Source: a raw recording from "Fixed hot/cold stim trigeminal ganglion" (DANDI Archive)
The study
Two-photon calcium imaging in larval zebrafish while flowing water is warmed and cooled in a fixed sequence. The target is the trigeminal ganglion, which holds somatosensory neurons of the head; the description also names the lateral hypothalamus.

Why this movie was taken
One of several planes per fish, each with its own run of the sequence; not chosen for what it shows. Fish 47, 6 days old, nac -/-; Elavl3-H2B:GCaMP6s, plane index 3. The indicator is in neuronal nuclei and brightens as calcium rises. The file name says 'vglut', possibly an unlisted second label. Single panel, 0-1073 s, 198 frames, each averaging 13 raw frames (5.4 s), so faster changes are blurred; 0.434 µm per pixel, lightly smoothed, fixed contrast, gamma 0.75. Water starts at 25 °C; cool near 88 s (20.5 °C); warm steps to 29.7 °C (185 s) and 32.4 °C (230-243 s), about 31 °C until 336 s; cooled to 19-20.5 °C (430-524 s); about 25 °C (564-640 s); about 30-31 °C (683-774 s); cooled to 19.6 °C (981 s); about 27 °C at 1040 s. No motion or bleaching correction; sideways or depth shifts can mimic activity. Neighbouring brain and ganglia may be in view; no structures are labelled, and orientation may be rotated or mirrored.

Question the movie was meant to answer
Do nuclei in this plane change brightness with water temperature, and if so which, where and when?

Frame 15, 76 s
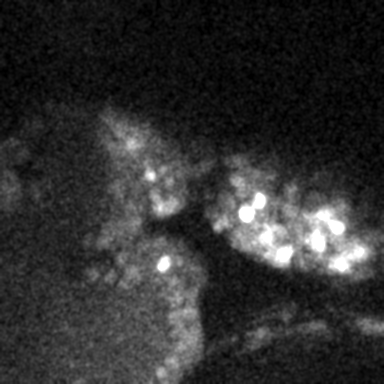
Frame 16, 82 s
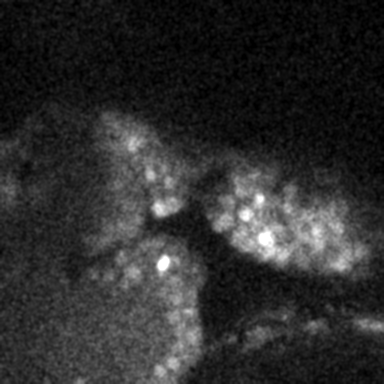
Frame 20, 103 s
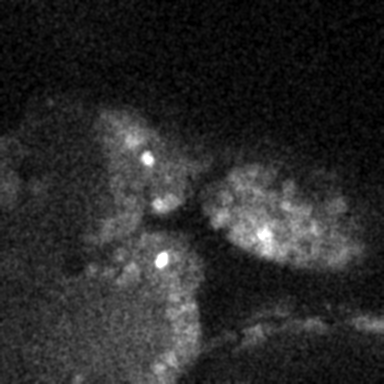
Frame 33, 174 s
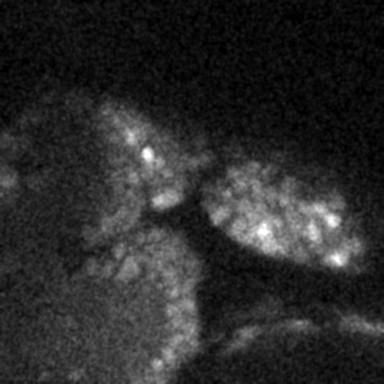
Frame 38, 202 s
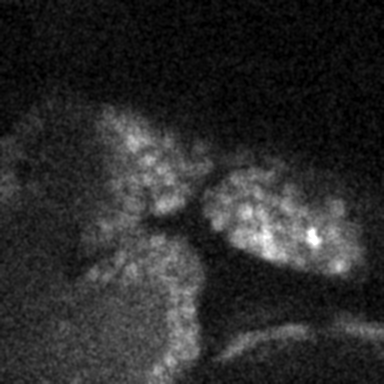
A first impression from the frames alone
The same small set of cluster neurons fires together under very different thermal conditions. The frames show about six to ten nuclei at closely matching sites brightening within one sample at 76 s (cooling), 599 s (steady 25 °C), 997 s (just after the cold trough) and 1035 s (about 27 °C). Many dim neighbours do not take part. The strongest bursts, at 76 and 599 s, are not in warm water. A fixed ensemble that ignores temperature value and direction suggests a shared receptive field or modality, such as touch, strain from the fish's own movement, or flow. Shifts of the thin layer at several bursts favour movement. The cause is inferred, because movement was not recorded.

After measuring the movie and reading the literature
Some face-sensing nerve cells fire as one group
In a young zebrafish, much the same 7 to 10 of about 29 cells in a probable face-sensing ganglion lit up within the same five-second frames in four strong bursts, in cool, mild and rewarming water, and the cause is unknown.

The cause of these bursts could not be tested: movement was not recorded, no touch was given, and raw frames were not available. What can be tested is whether the same cells repeat, and they do.

The cluster beside the brain is probably the trigeminal ganglion. After registering it on itself and spacing the ROIs, 10, 9, 7 and 10 of 29 nuclei brighten at 76, 599, 997 and 1035 s. Six take part in all four and eleven in any; overlap is 0.9-1.0 among three bursts and 0.55-0.60 with the weakest, at 997 s. Cells ranked in other, warm-water events predict the four bursts (rho 0.72), and members remain more correlated than outsiders with the bursts left out, though more weakly (0.41 against 0.08). Neighbours hardly change, which argues against a focus shift. Averaging limits 'together' to 5.4 s, and the 76 s burst builds over two samples.

Similar sets appear in 3 of 5 other movies, in 2 of 3 fish; fish 47 plane 5 and fish 53 lack them.

The first reader's 'ignores temperature' holds for the four chosen bursts but not clearly for all events. Across three planes of one fish, 33 of 37 bursts fall in warm or warming water, 19 expected (p=0.005, category chosen afterwards). In this movie alone it is 9 of 11 and not significant (p=0.076), and fish 45 is similar (6 of 7, p=0.091). Warmth may raise the burst rate; it is not required for a burst.

'Movement' is the leading guess only. Outside-ganglion position motion is somewhat raised at bursts here (p=0.036) and across fish 47 planes (p=0.018), but not once fish 45 is added (p=0.062). Residual image change is raised in the pooled sets (p=0.003, 0.027) but null in this movie (p=0.46). Several bursts have no visible transient, and the largest motions have no burst. An event in the rig was suggested by coinciding burst times, but that was not significant after matching temperature (p=0.14-0.17). Polymodal nociceptors and endogenous activity remain open.

The nearest paper opened, PMC10423815, already reports strong spontaneous trigeminal transients of unknown source in larval zebrafish, and no response to water jets. What is left as new is a recurring co-active set, perhaps favoured by warmth. No source paper was found. Tracking the tail and jaw, then paralysing the fish, would decide between movement and the rest.

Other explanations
1. Warm-sensitive or polymodal nociceptors firing intermittently together, about 25%. For: 33 of 37 bursts over three fish 47 planes fall in warm (at least 28 °C) or warming water, 19.4 expected (p=0.005, category chosen after looking); 25 of 37 at or above 28 °C, 11.6 expected (p=0.036 with one common shift). Per movie: plane 4, 8 of 8 and plane 1, 15 of 17 (both p=0.015). Against: this movie alone is not significant (9 of 11, p=0.076; 7 of 11 at or above 28 °C, p=0.076), nor is fish 45 (6 of 7, p=0.091); two of the four strong bursts here are at 76 s (falling, 21.5 °C) and 599 s (steady 25 °C).
2. External mechanical event in the rig, about 12%. Burst times coincided across runs (4 and 6 of 11; p=0.026, 0.021), but this goes away once temperature is matched (p=0.14-0.17). PMC10423815 found no trigeminal response to water jets.
3. Endogenous, coupled or centrally driven ganglion activity, about 20%. Spontaneous trigeminal transients are in print (PMC10423815). Members are only weakly clustered (23.6 µm, random 30.4, p=0.067), which gives little support to local coupling.
4. Depth shift, registration or display artefact, about 5%: non-members do not change.
Ganglion identity rests on position and the file's stated target.

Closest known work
Nearest: PMC10423815 (opened, passages), two-photon imaging of larval zebrafish trigeminal neurons. Same: strong spontaneous calcium peaks in most recordings, source unclear. Also two touch subtypes and no trigeminal response to water jets. Differs: no temperature stimulus, and the passages read do not describe a fixed co-active group. I could not view its traces, so synchrony may be visible there. Left as new: the repeated membership, and its tendency to occur in warm or warming water.
PMC9522796 (opened, passages): neonatal mouse trigeminal ganglion ex vivo; mostly unsynchronised spontaneous activity, a few nearby pairs correlated.
PMC12222022 (opened, passages): mouse trigeminal neurons; gentle touch and heat segregate, nociceptors often polymodal.
PMC5499942 (opened, passages): mechanosensory feedback shapes larval zebrafish swimming, spinal system.
PMC12633415 (opened, passages): zebrafish trpa1b trigeminal neurons respond to heat above 37 °C, in paralysed fish.

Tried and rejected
Depth shift or general brightening as main cause: rejected. ROI counts of a check: replaced by spaced ROIs. Whole-field motion ranks (0.80 and 0.72): not relied on, since bright nuclei can pull the registration. Cross-run coincidence: not significant after matching temperature. Complete independence from temperature: not supported by the pooled events, though this movie alone cannot settle it. First-component clustering missed fish 45's group; correlation clustering found it. Brain cells as movement proxy: little correlated signal.

Could processing have produced it? Averaging 13 raw frames means 'together' is within 5.4 s; cells firing in sequence would look simultaneous, and order is unknown. It could not make the same cells repeat. Smoothing and saturation let bright nuclei spill into adjacent ROIs, hence the spaced recount. Excerpting is not an issue: all 198 frames were used. The single plane hides members above and below.

